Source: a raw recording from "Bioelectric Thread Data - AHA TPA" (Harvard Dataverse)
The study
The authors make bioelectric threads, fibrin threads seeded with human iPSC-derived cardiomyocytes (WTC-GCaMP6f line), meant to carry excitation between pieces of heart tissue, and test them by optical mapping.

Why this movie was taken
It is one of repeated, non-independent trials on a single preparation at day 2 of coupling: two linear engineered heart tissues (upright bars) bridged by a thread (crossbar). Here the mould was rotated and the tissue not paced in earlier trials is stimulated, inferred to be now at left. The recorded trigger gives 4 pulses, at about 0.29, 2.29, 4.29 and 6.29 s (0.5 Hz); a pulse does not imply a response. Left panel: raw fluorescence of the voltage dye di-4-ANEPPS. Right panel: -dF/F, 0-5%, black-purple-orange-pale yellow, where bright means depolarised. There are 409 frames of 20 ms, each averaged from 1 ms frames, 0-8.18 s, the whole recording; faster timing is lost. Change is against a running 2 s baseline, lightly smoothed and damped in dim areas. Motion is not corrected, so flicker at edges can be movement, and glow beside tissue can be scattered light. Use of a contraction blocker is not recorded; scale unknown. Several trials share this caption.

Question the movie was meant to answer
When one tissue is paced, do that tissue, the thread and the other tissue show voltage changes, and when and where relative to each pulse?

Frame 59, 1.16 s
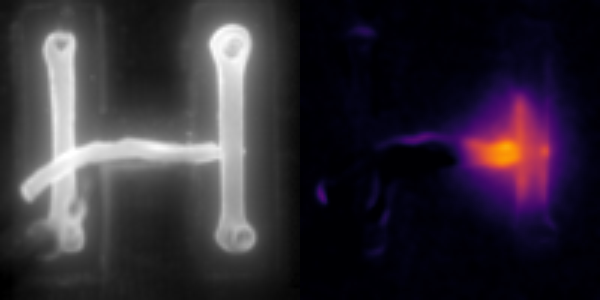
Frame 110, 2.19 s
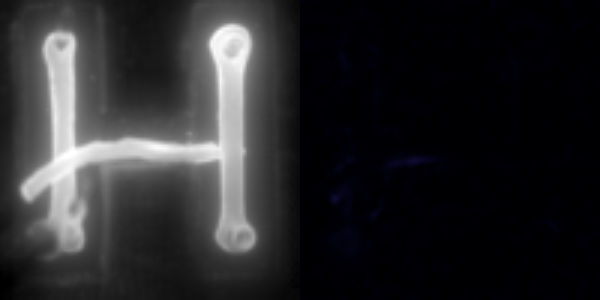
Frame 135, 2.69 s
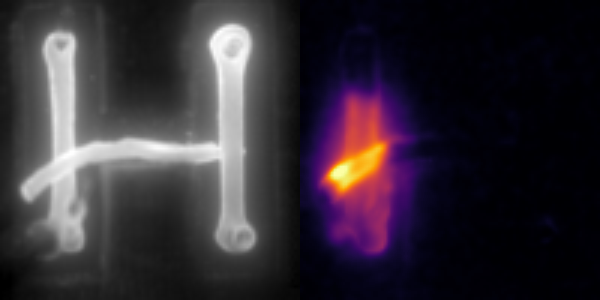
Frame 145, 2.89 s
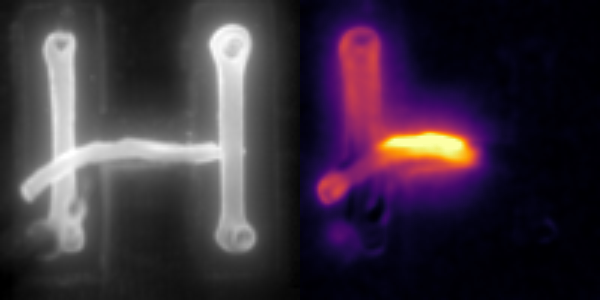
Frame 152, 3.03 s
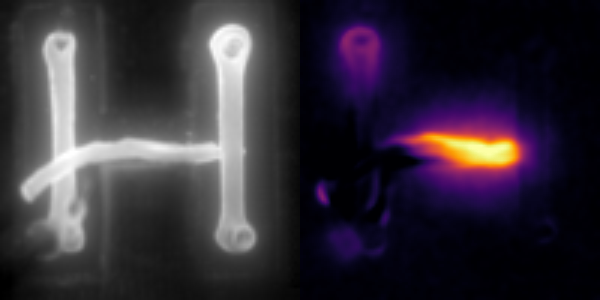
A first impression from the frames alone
A stub on the far edge fires before most of the muscle between it and the thread. Seen: in each beat a small protrusion on the far edge, level with the thread, brightens before or with the near edge and ahead of the intervening muscle (visible at 1.16, 5.13 and 5.21 s). Inference: the thread probably continues beneath the tissue, so the stub is its cut end. The contact would then be a buried length of thread, and part of the 0.06 s wait may be ordinary conduction along it. It raises the question of why a thread touching the muscle across its whole width does not excite it everywhere along that width.

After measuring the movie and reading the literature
Thread seems to conduct on past muscle it crosses
In the one preparation filmed, a thread of human heart cells joining two strips of engineered heart muscle seems to run on, hidden, across the far strip, carrying its electrical wave to the far edge about 0.1 second or more before the muscle there fires.

What could not be tested comes first: nothing here images depth, there is one crossing in one preparation, and frames are 20 ms. That the thread lies under or within the tissue is inferred.

The thread appears to stop at the near edge of the unpaced tissue. A small bump on the opposite edge, level with it, is visible in raw fluorescence. In 12 of 12 beats of three trials it gives the largest one-frame local step anywhere on that edge, by a modest 1.3-1.8 fold, and stays on for 254 ms, like an action potential.

Its timing identifies it as thread. The visible thread's speed, carried through the tissue, predicts it to 2-11 ms in 12 of 12 beats. When the thread slows at 1.5 Hz the hidden stretch slows with it: 111-115 ms for ten visible pixels, 110-118 for the next ten, in seven of seven beats, against 71-76 and 66-72 in four of four at 0.5 Hz; three beats after a pause also match. When muscle drives the thread, in 038, the stub fires about 165 ms after the muscle beside it and 40 ms after the thread at the near edge, in four of four beats.

The first reader's wording needs narrowing. The stub precedes far-edge muscle in 12 of 12 beats at 0.5 Hz and 10 of 10 at 1.5 Hz. At 0.5 Hz it is level with the earliest near-edge muscle; it leads clearly only at 1.5 Hz. The muscle between is contaminated by thread light and unresolved.

The most interesting reading, that thread and muscle exchange excitation mainly near one edge, is likely but not secured. For it: muscle breaks out at the near edge in 12 of 12 beats, and neither muscle nor thread tip fires its neighbour promptly at the far side. Against it: far-edge muscle is earliest close to the stub, broadly; an early stub component rises with the muscle in unpaced beats; the stub is consistently later than the straight-line prediction, by 19-29 ms at 1.5 Hz, and earlier by about 13 ms in 038. Weak coupling along the whole crossing, or slow firing by the tip, is not excluded. The mechanism of the wait is untested, but conduction along the buried length does not explain it.

The record does not mention this and no paper was found. Nearest is optical mapping of rabbit Purkinje fibres passing muscle and joining it at discrete junctions, with 2-13 ms delays. What is left as new is one engineered example with rate and reversal tests.

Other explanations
(a) Tissue-edge movement: about 0.03. Against: one-frame step, action-potential-length plateau, no dipole, order relative to muscle reverses with direction, timing follows thread speed with rate. For: movement is visible in 033, and 038 shows negative dips at the stub before its step.
(b) Scattered or guided thread light: about 0.03. Against: stray light at the far edge rises near 700 ms, the stub at 770 ms.
(c) A lump of the muscle itself: about 0.02. Against: fires about 100 ms before adjacent muscle from the thread side and about 165 ms after it from the muscle side.
(d) Weak coupling along the whole crossing, or slow firing of far muscle by the thread tip: about 0.35 as an alternative to near-edge coupling. For: early mid-width component; far-edge muscle earliest near the stub, early stub component in 033. Against: hidden travel time matches visible travel time across rates; near edge fires before far edge in 12/12 at 0.5 Hz.

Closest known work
PMC10154624 (opened), nearest: optical mapping of rabbit Purkinje fibres that run past muscle and fire it at discrete junctions after 2-13 ms. Same: a cable passing muscle with local junctions and delay. Differs: native sheathed tissue, much shorter delays. Left as new: the same behaviour, in one engineered thread-tissue crossing, tested by rate and by reversal.
PMC12089142 (opened): many Purkinje-muscle junctions silent, attributed to source-sink mismatch.
PMC3917859 (opened): model of discrete junctions with two-way delays.
PMC6004416 (opened): cardiomyocytes on fibrin microthreads, speed along the thread only; no coupling to muscle in the passages read.
PMC12477673 (opened): engineered tissues implanted in rabbit heart, coupling delay 89 +/- 50 ms; no thread. PMC6610482 and PMC10528042: abstracts only.

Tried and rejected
50%-of-peak times near the thread were rejected because stray light gives a false upstroke near 700 ms. Near-edge rows y48-54 in a check (about 150-172 ms) follow thread repolarisation through the subtraction and are not used. One y46 value in a check (179 ms) is a peak-picking failure; a check gives 2 ms for that beat. A check prints microseconds. The truncated last 057 beat is excluded; its missing beat is silent in the thread too. Could processing have made it? Spatial smoothing and dim-area damping can blur or scale the stub but not give it its own time; the bump is in the raw panel, and the raw panel's stub steps about -0.8 to -1.0% in the same frame with smaller changes beside it. Frame averaging (20 ms) limits single times and can hide order within one frame, which is why near edge and stub are called level at 0.5 Hz. Excerpting is not an issue: every beat of the full recording was used. Colour inverted with inferno, small residual. No scale, so no cm/s.

